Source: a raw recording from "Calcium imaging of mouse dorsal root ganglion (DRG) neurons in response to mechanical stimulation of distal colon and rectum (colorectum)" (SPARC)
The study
The authors keep T12 to S1 ganglia connected to the colorectum ex vivo, stimulate the gut by distension, mucosal shear and then chemicals, and record which sensory neurons respond and where they lie.

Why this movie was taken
It is one of many recordings made to survey colorectal afferents ganglion by ganglion; nobody chose it for what it shows, and it may be uneventful. It shows the T12 DRG of a female mouse, 16.7 weeks, saline group. The file name indicates mucosal shear (fluid flow along the colorectal lining; 20-30 ml/min in the record). VGLUT2 neurons express GCaMP6f (brighter when calcium rises); widefield. Only a small share of the neurons serve the colon. Top: fluorescence, reduced in size. Bottom: same field, aligned, each spot's rise over baseline relative to its surroundings (black none, white 4%), lightly smoothed; it hides field-wide changes, and focus shifts, movement or debris can light it up. Rings or crescents there during shifts are probably dust. 175 frames, 0 to 34.8 s, one kept in 12, so brief events can be missed. Stimulus onset and scale are not recorded; the record's pixel size and frame rate do not fit this file.

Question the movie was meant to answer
Do any neurons in this ganglion change their calcium signal during mucosal shear, and if so which, when and for how long?

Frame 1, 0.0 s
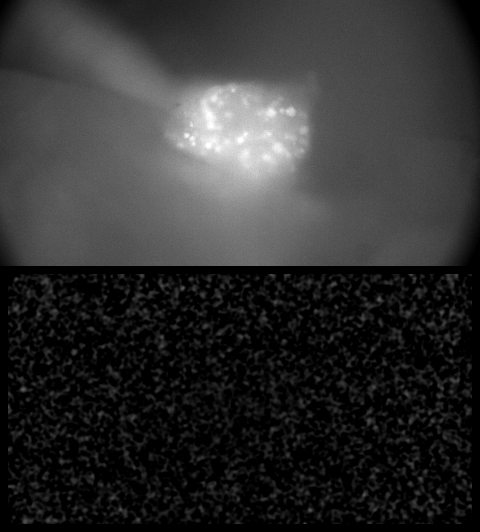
The T12 ganglion holds the cell bodies of sensory neurons whose axons split, one branch running to peripheral tissue and the other to the spinal cord. Here the VGLUT2 neurons, the glutamatergic majority of DRG cells, carry GCaMP6f and stand out as bright round somata packed inside the ganglion. A paler strand joining one end is probably the spinal nerve or dorsal root.

Only a few of these neurons should reach the colorectum, since most thoracolumbar afferents serve skin, muscle and other viscera. In a shear-sensitive afferent, flow along the mucosa would open mechanically gated channels in the endings. The resulting spikes would travel to the ganglion and invade the soma, where voltage-gated channels admit calcium. A spike burst should therefore appear as a soma-sized brightening that rises quickly and decays more slowly as calcium is cleared. Other work finds such mucosal afferents mainly in the pelvic pathway to lumbosacral ganglia, so few or no responders at T12 would be unsurprising.

At this moment no neuron shows a distinct calcium rise: the change map carries only fine speckle, no stronger over the ganglion than outside it. The bright somata probably differ in GCaMP level, resting calcium and depth, so their brightness alone is not evidence of firing.

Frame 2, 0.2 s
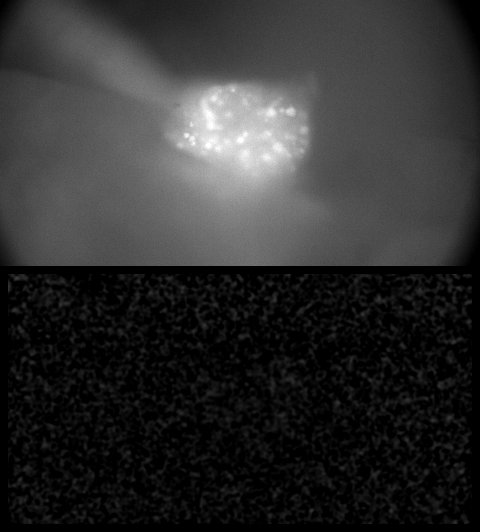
The ganglion stays quiet over this 0.2 s: no VGLUT2 neuron shows a calcium rise that stands apart from the background. The speckle in the change map has rearranged rather than persisted, and no patch of soma size brightens over the ganglion, so it is probably detector noise rather than spiking. The same somata keep the same relative brightness, which fits stable differences in GCaMP level, resting calcium or depth.

The interval is long enough to catch the start of a response, since in other neurons GCaMP6f begins to brighten within tens of milliseconds of a spike burst. In a similar lumbosacral preparation even one spike usually raised a soma's GCaMP6f by more than 3% (PMC6513768), so a well-focused neuron that fired should show, while a deep or blurred one might not. The quiet therefore argues against firing in the clearer cells, but it does not show that colorectal afferents are insensitive to shear, because flow may not yet have begun.

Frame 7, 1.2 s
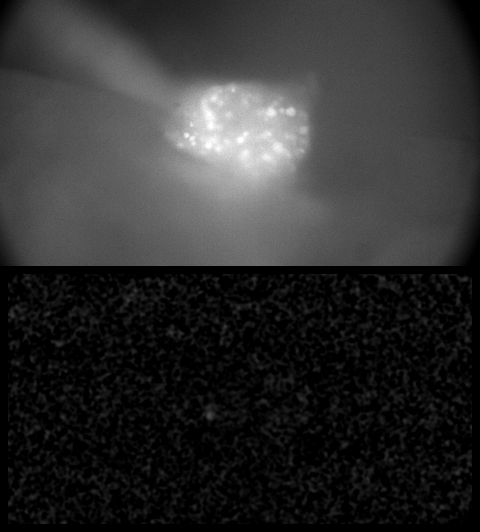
One VGLUT2 neuron has probably begun to take up calcium. A compact, soma-sized patch rises about 1% over baseline, clearly above the speckle, in the half of the ganglion nearer the nerve strand and close to the ganglion's border. It is centred on the flank of a bright soma rather than on its middle, so the active cell is probably a dimmer neuron that partly overlaps its bright neighbour. The rise is at most faintly hinted at by 1.0 s and distinct by 1.2 s. An onset within about 0.2 s fits spikes invading the soma and opening voltage-gated calcium channels, and is faster than a slow drift in resting calcium would be.

The other nearby somata do not brighten with it and the ganglion as a whole stays still, which argues against tissue movement. If it is firing, slow decay over the next second or so would support that. Whether shear drove it is unknown: the neuron may not serve the colon, and DRG neurons can also fire spontaneously.

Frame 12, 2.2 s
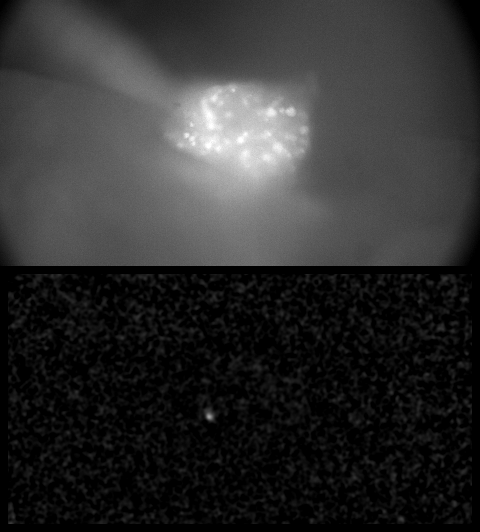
The same VGLUT2 neuron keeps gaining calcium: its GCaMP6f signal climbs from about 1% to roughly 2.5% over baseline, with most of the gain before about 1.8 s and no decay yet. A climb lasting a full second does not fit one spike. It fits a train of spikes, each admitting calcium through voltage-gated channels before pumps and mitochondria have removed the last. In a similar lumbosacral preparation the GCaMP6f signal of single spikes took 1 to 2 s to fade and summed at rates above 0.5 Hz (PMC6513768). Release from internal stores could add to the entry. Out-of-focus light and the overlapping bright neighbour probably dilute the percentage, so the true rise in the soma may be larger.

The signal stays confined to that one cell and no other neuron joins it. The ganglion has not shifted measurably while the signal more than doubled, so firing is a much better account than movement. One active cell fits a sparse colorectal projection, but without the flow onset, shear-evoked and spontaneous firing cannot be told apart.

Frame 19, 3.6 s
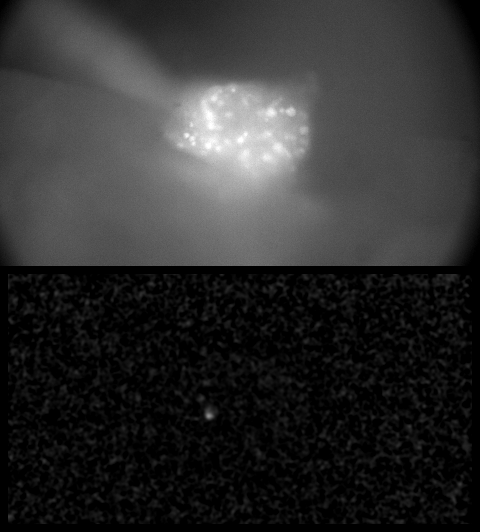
The active VGLUT2 neuron passes its calcium peak and then holds a lower plateau. Its GCaMP6f signal rises further to about 3% over baseline at 2.8 s, loses roughly a quarter of that by about 3.4 s, and levels off a little above 2% at 3.6 s. The quick first fall is about as fast as GCaMP6f usually dims once entry drops. The levelling-off suggests that the cell has not fallen silent: it has probably slowed from a brief fast discharge to lower-rate firing, at which entry again nearly balances removal by membrane pumps, the ER and mitochondria. Slow clearance from a well-loaded soma could also flatten the curve.

The signal has a dim shoulder over the bright soma beside it, which is probably light spreading from the active cell into its overlapping neighbour, though the neighbour could itself be weakly active. About two soma widths away a faint spot under 1% is visible from about 3.2 s; it is too weak to call a second responder. The rest of the ganglion stays quiet.

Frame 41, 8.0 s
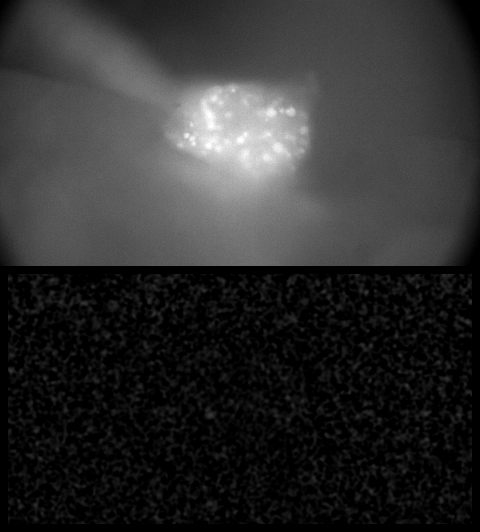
The active VGLUT2 neuron keeps its calcium raised for several seconds and then loses most of it in uneven steps. Its GCaMP6f signal holds near 2% over baseline until about 5.8 s, with a slight crest near 5.6 s, and falls to about 1.4% by 6.8 s. At 7.0 s it jumps back to about 1.7% within 0.2 s before sinking to just under 1% at 7.8 to 8.0 s.

A soma that was only clearing calcium should decline smoothly. A plateau of 3 s followed by a fall and a sudden partial recovery fits continued spiking at a falling rate, with the step at 7.0 s probably one spike or a very short burst reaching the soma. Between such inputs, pumps and mitochondria get ahead and the signal drops. The ganglion does not move at that moment, so a shift of tissue is an unlikely cause.

The faint spot seen at 3.6 s fades without growing, and no other neuron joins in. A discharge lasting seconds could match shear or a spontaneous burst, and its decline cannot be tied to flow stopping.

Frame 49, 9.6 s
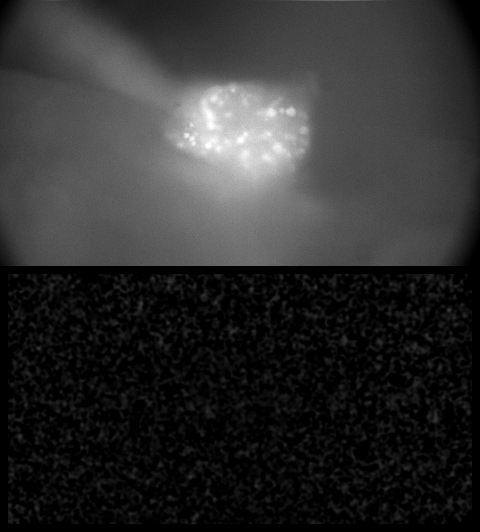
The active VGLUT2 neuron probably receives another small input of spikes and then clears the calcium again. From just under 1% over baseline at 8.0 s its GCaMP6f signal recovers to about 1.4% at 8.6 s, then sinks to about 0.6%, within the speckle, by 9.6 s.

The recovery is smaller than the one at 7.0 s and could be partly noise, but it lasts for several successive moments at the same soma. With that earlier step, it makes the falling phase look like a sequence of small, separate inputs rather than a single slow clearance. Each fades over about a second, as single GCaMP6f transients do in DRG somata in a similar preparation (PMC6513768). The neuron is therefore probably still firing, but at under one spike or short burst per second.

No other soma gains calcium. The trigger remains unknown: a dying discharge of this kind could follow a brief shear stimulus, adapt during a sustained one, or arise spontaneously.

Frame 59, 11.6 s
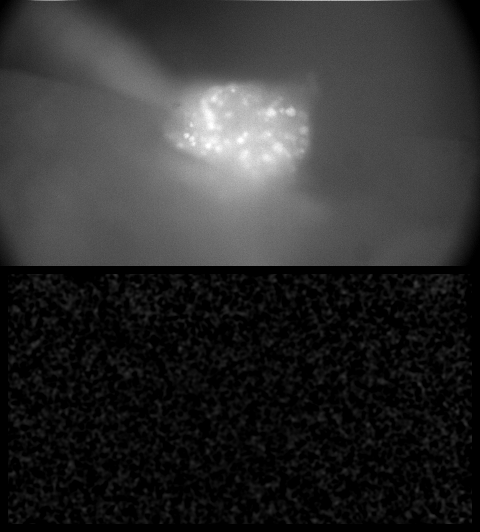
The same VGLUT2 neuron very probably fires once more. After sinking into the speckle at 9.8 s, its GCaMP6f signal jumps at 10.0 s to about 1% and reaches 1.3% over baseline at 10.2 s. It loses half of that by about 10.6 s and is near the detection limit from 10.8 to 11.6 s.

A rise completed within about 0.2 s and a fall over roughly half a second to a second is the shape expected of one spike, or a very short burst, reported by GCaMP6f. Starting from near baseline, it shows how fast this soma clears a small calcium load. Its longer excursion before this therefore cannot be explained by slow clearance alone and more probably needed repeated spikes. The ganglion does not shift at that moment, and the signal sits on the same cell as before, so movement is unlikely.

No other neuron gains calcium. If flow is running, it is not driving detectable sustained firing here by the end of this interval.

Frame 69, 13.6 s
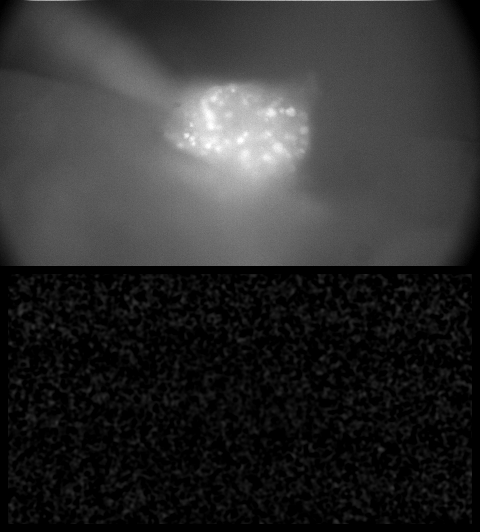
The ganglion stays at rest: no VGLUT2 neuron gains calcium between 11.6 and 13.6 s, and the faint speckle over the somata rearranges from frame to frame and is no stronger than outside the ganglion.

The previously active neuron also stays silent. The last trace of its calcium excess is gone by about 12 s, some 2 s after its final transient. Pumps and mitochondria have probably removed the extra calcium, and no further burst has followed.

If flow is still running, this neuron has probably adapted or was never driven by shear; if flow has stopped or not begun, the quiet says nothing about shear sensitivity. A transient as large as the one at 10.0 s would have been seen in any of the clearer cells, but spikes in deep or blurred somata could still pass undetected in widefield.

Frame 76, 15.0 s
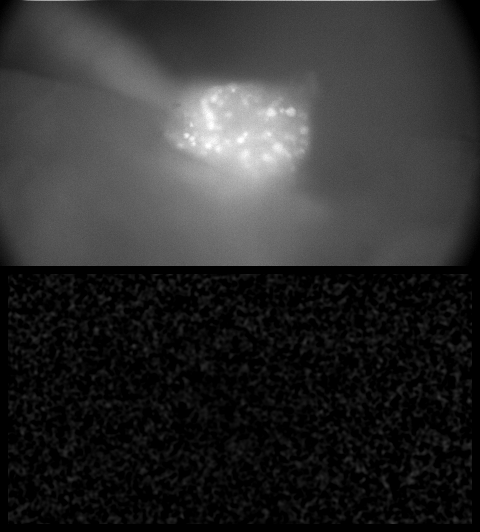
The ganglion remains at rest: between 13.6 and 15.0 s no VGLUT2 neuron, including the one that was active earlier, shows a calcium rise that lasts from one frame to the next. The change map holds only shifting speckle, no stronger over the somata than over the surrounding tissue, so calcium entry and removal are probably balanced at resting level in the cells that can be seen.

The earlier neuron has now gone nearly 5 s without a detectable signal since its blip at 10.2 s. That makes regular bursting at intervals of a few seconds less likely and leaves its rise looking like a single episode, whether evoked or spontaneous. The silence does not separate an adapted shear afferent from a cell unrelated to the colon, because the timing of flow is still unknown.

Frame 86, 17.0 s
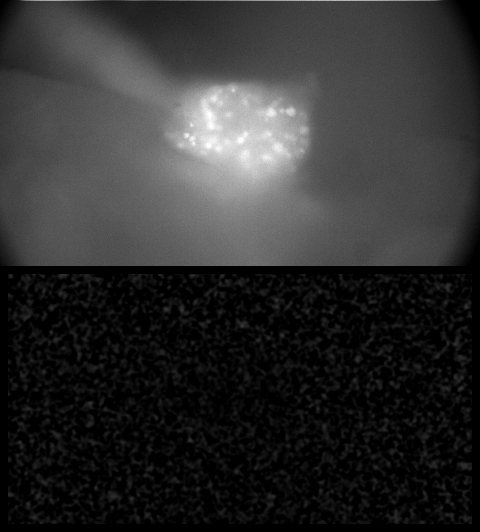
The ganglion stays at rest from 15.0 to 17.0 s: no VGLUT2 neuron holds a calcium rise from one frame to the next, and the earlier active neuron has now been silent for nearly 7 s. The change map's speckle is, if anything, fainter over the bright ganglion than outside it, as expected where more light makes the proportional noise smaller. A soma rising by 1% or more, as that neuron did at its onset, should therefore have stood out, so the quiet is probably a real lack of strong bursts in the visible cells rather than poor sensitivity. Deeper somata, blurred by scattered light, could still fire unseen.

This silence already exceeds the gaps of 1 to 2 s between the neuron's last separate brightenings by several fold. The discharge has therefore probably ended rather than merely slowed, but that cannot show whether shear caused it.

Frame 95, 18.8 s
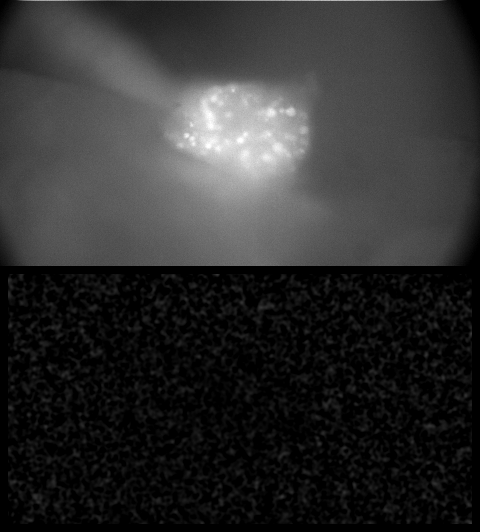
The ganglion stays at rest from 17.0 to 18.8 s: no VGLUT2 neuron holds a calcium rise from one frame to the next, and the faint speckle keeps rearranging without settling on any soma. The earlier active neuron has now been silent for about 8.5 s since its last transient, nearly as long as its whole response lasted.

Calcium clearance has nothing more to explain, because its signal had already returned to baseline. The cell has probably stopped firing, either because its drive ended, because its endings adapted, or because a spontaneous episode ran out. The frames cannot choose between these without the timing of flow. The other visible neurons, silent throughout except for one doubtful faint spot early on, still give no sign of a shared response to shear.

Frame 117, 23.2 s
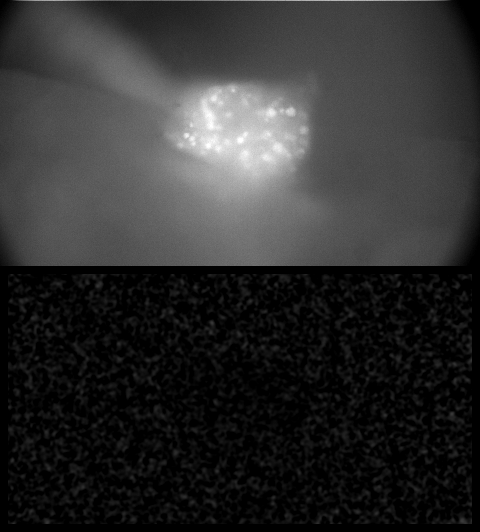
The ganglion stays at rest from 18.8 to 23.2 s: no VGLUT2 neuron builds a calcium rise that persists. Neither a response as slow as the earlier one nor a single sharp transient like that at 10.0 s appears in any of the clearer somata. The somata also keep their raw GCaMP6f brightness apart from a very slow dimming, probably bleaching, so there is no ganglion-wide calcium rise of the kind the change map would hide.

The earlier active neuron has now been silent for about 13 s, well beyond the length of its response. If flow was already running, any shear drive to this cell was probably transient, with its endings adapting. If flow began only recently, it has not yet recruited a detectable afferent here. A spontaneous episode in a neuron unrelated to the colon remains just as possible.

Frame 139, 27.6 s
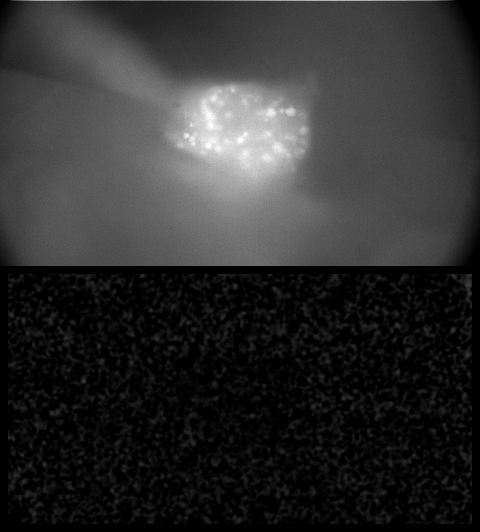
The ganglion stays at rest from 23.2 to 27.6 s: no VGLUT2 neuron builds a calcium rise that persists between the moments seen, and the raw GCaMP6f brightness of the somata looks steady. The only slightly stronger patch in the change map lies at the field's far edge, well outside the ganglion, so it does not come from a neuron seen here.

The earlier active neuron has now been silent for about 17 s, roughly twice as long as its response lasted. Its pumps and mitochondria are probably just holding calcium at rest, with too little spiking to shift that balance detectably. If its activity was spontaneous, strong episodes in this cell are infrequent; if shear drove it, that drive did not last. One episode is too few to separate these, and the flow timing remains unknown. As a survey result, T12 still offers one candidate responder and no group response.

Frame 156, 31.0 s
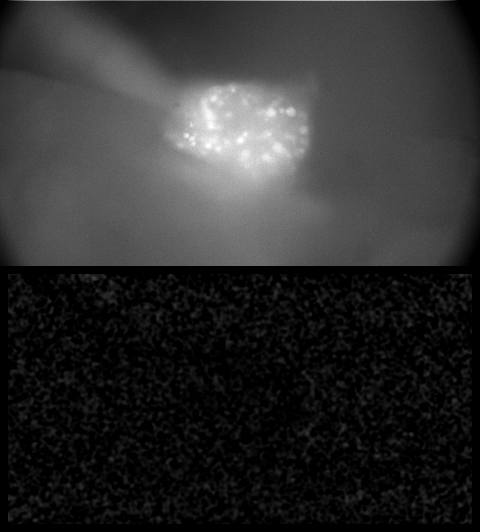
The ganglion stays at rest from 27.6 to 31.0 s: no VGLUT2 neuron builds a calcium rise that lasts between the moments seen, and the raw GCaMP6f brightness of the somata looks unchanged. A faint patch at the end of the ganglion away from the nerve strand at 29.2 s is gone by 29.8 s. A thin, weak line along that same border at 31.0 s follows the tissue edge rather than a soma, so slight movement or noise explains it better than firing.

The earlier active neuron has now been silent for almost 21 s since its last transient. Its calcium probably remains at a resting balance between leak and removal. Because the somata around it stay sharp and in place, loss from view is an unlikely reason for the silence. If flow has been running, any drive from shear to this cell was brief; otherwise its one episode was probably spontaneous or came from another tissue.

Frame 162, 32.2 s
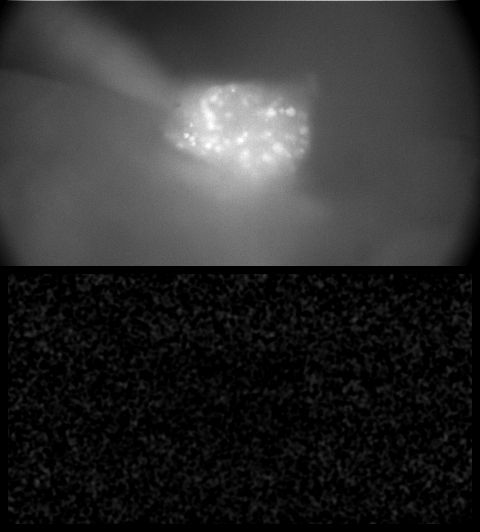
The ganglion stays at rest from 31.0 to 32.2 s: no VGLUT2 neuron, including the one active earlier, holds a calcium rise from one moment to the next, and the somata keep their raw GCaMP6f brightness. These moments are only 0.2 s apart, so even a short burst that raised a soma by about 1% should have left a trace in two or three of them. GCaMP6f usually takes several hundred milliseconds to dim after calcium falls.

By the same reasoning, the weak line along the ganglion's border at 31.0 s was probably not neuronal, since it is already lost in the speckle at 31.2 s.

The earlier active neuron has now been silent for 22 s since its last blip. Either its drive has ended or it now fires too sparsely to disturb resting calcium detectably, and without the flow timing its one episode still cannot be assigned to shear.

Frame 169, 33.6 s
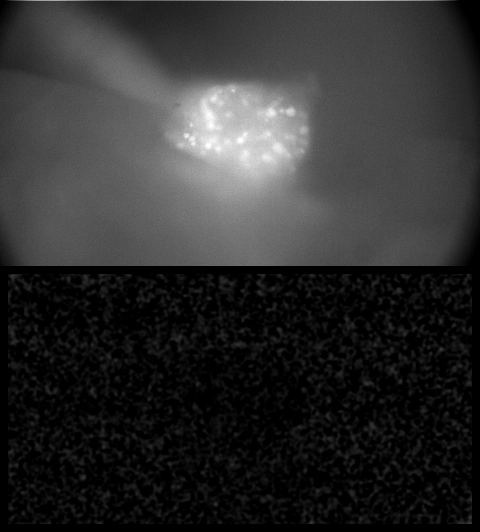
The ganglion stays at rest from 32.2 to 33.6 s. No VGLUT2 neuron holds a calcium rise from one moment to the next, the speckle is no stronger over the somata than outside the ganglion, and the raw GCaMP6f brightness looks steady. The earlier active neuron has now been silent for more than 23 s since its last blip.

This quiet rules out strong new bursts in the visible cells but not steady activity. A neuron firing at a constant rate throughout would hold its calcium at a raised plateau, which would count as its baseline and leave no mark in the change map. If flow was running before the recording began, a slowly adapting afferent could be hidden this way. That is only a possibility, and nothing in the frames points to such a cell.

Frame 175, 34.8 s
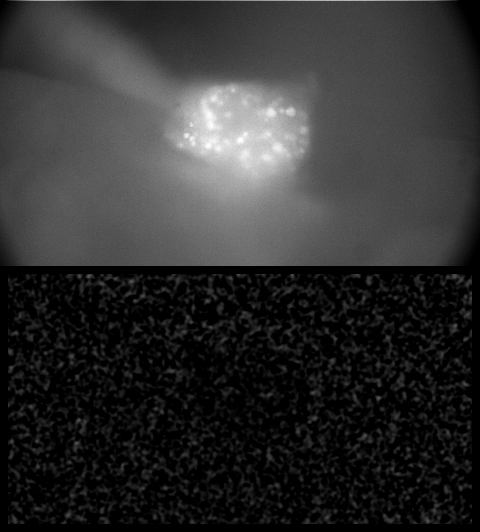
The ganglion ends the recording at rest: from 33.6 to 34.8 s no VGLUT2 neuron holds a calcium rise, and the somata keep their raw GCaMP6f brightness. The speckle strengthens at 34.8 s, but it does so across the whole field and stays weaker over the ganglion than outside it, so it is noise (perhaps less smoothing at the last frame) rather than many neurons firing together.

Over about 35 s, this T12 ganglion offers one candidate responder. Its calcium rose from about 1.2 s, peaked near 3% at 2.8 s, held about 2% until 5.8 s, and fell unevenly, with a last sharp transient at 10.0 s. It has shown no detectable rise in the more than 24 s since. A spike train that slowed and stopped is the likeliest account; movement is unlikely, because the ganglion stayed still. A brief shear response that adapted, a spontaneous episode and input from another tissue all still fit. Repeating the flow with a known onset, and checking that this cell projects to the colon, would help separate them.

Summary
The T12 ganglion houses sensory cell bodies linking peripheral tissue to the spinal cord. When a nerve ending is excited, spikes travel to the ganglion and can invade the soma, where voltage-gated channels admit calcium and GCaMP6f brightens. Pumps, the ER and mitochondria then remove the calcium.

Most visible VGLUT2 neurons stayed at rest throughout. One neuron, in the half nearer the nerve strand and beside a bright soma it partly overlaps, began to gain calcium at about 1.2 s and peaked near 3% over baseline at 2.8 s. It dropped quickly to about 2%, held that until 5.8 s, then fell unevenly, with a step back up at 7.0 s, a weaker one near 8.4 s and a sharp last transient at 10.0 s. It was at baseline by about 12 s. Neither it nor any other neuron showed a convincing rise afterwards. This course probably reflects a spike train that slowed and stopped. The ganglion did not shift measurably, so movement is an unlikely cause.

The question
The movie answers this partly. One neuron very probably changed its calcium signal: it is absent at 0.0 s, distinct from 1.2 s, about 2 to 3% at 2.2 to 5.8 s, just under 1% at 8.0 s, briefly back at 10.0 to 10.4 s, and absent at 15.0, 27.6 and 34.8 s. The response lasted about 9 to 10 s, if the time labels are right. A faint spot at 3.2 to 3.6 s is too weak to count. The other clear somata showed no rise of 1% or more; deep cells or steady firing could have been missed.

The movie cannot show that shear caused this, because flow onset is unknown and the neuron was not shown to serve the colon. Other recordings of this ganglion do not settle it. At the same place there is no rise in a distension recording at this focus or in a deeper-focused shear recording, but a rise of about 1.5% begins near 32 s in a deeper-focused distension recording. So the activity does not follow one stimulus consistently, which weakens the link to shear. In its favour, several neurons in an L6 shear recording rise early and decline over several seconds in a similar way. Mucosal afferents are also rare in the splanchnic pathway serving T12, about 1% of afferents (PMC6288476).

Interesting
1. The neuron's decline was stepped, not smooth. The transient at 10.0 s rose within about 0.2 s and halved in about half a second, so this soma clears a small load quickly and its 9 s response probably needed repeated spikes. In a similar preparation single spikes are visible as rises above 3% that fade in 1 to 2 s (PMC6513768). I am fairly sure of the steps at 7.0 and 10.0 s and unsure of that at 8.4 s. Recording spikes from this soma during imaging would test it.

2. The neuron is active in one shear and one distension recording but silent in others. It could be a spontaneously active cell, one serving another tissue, or a colorectal afferent with a variable response. My confidence in the match between recordings is moderate, because the focus differs. Repeated trials with timed flow, a no-flow control and tracer from the colon would separate these.

3. A dim shoulder covered the bright soma next to the active one. Scattered light is the likeliest cause. Coupling through satellite glia is less likely at this age: no dye coupling was found in 3-month-old mice, only from 8 months (PMC9916822). My confidence is low. Confocal imaging would test it.

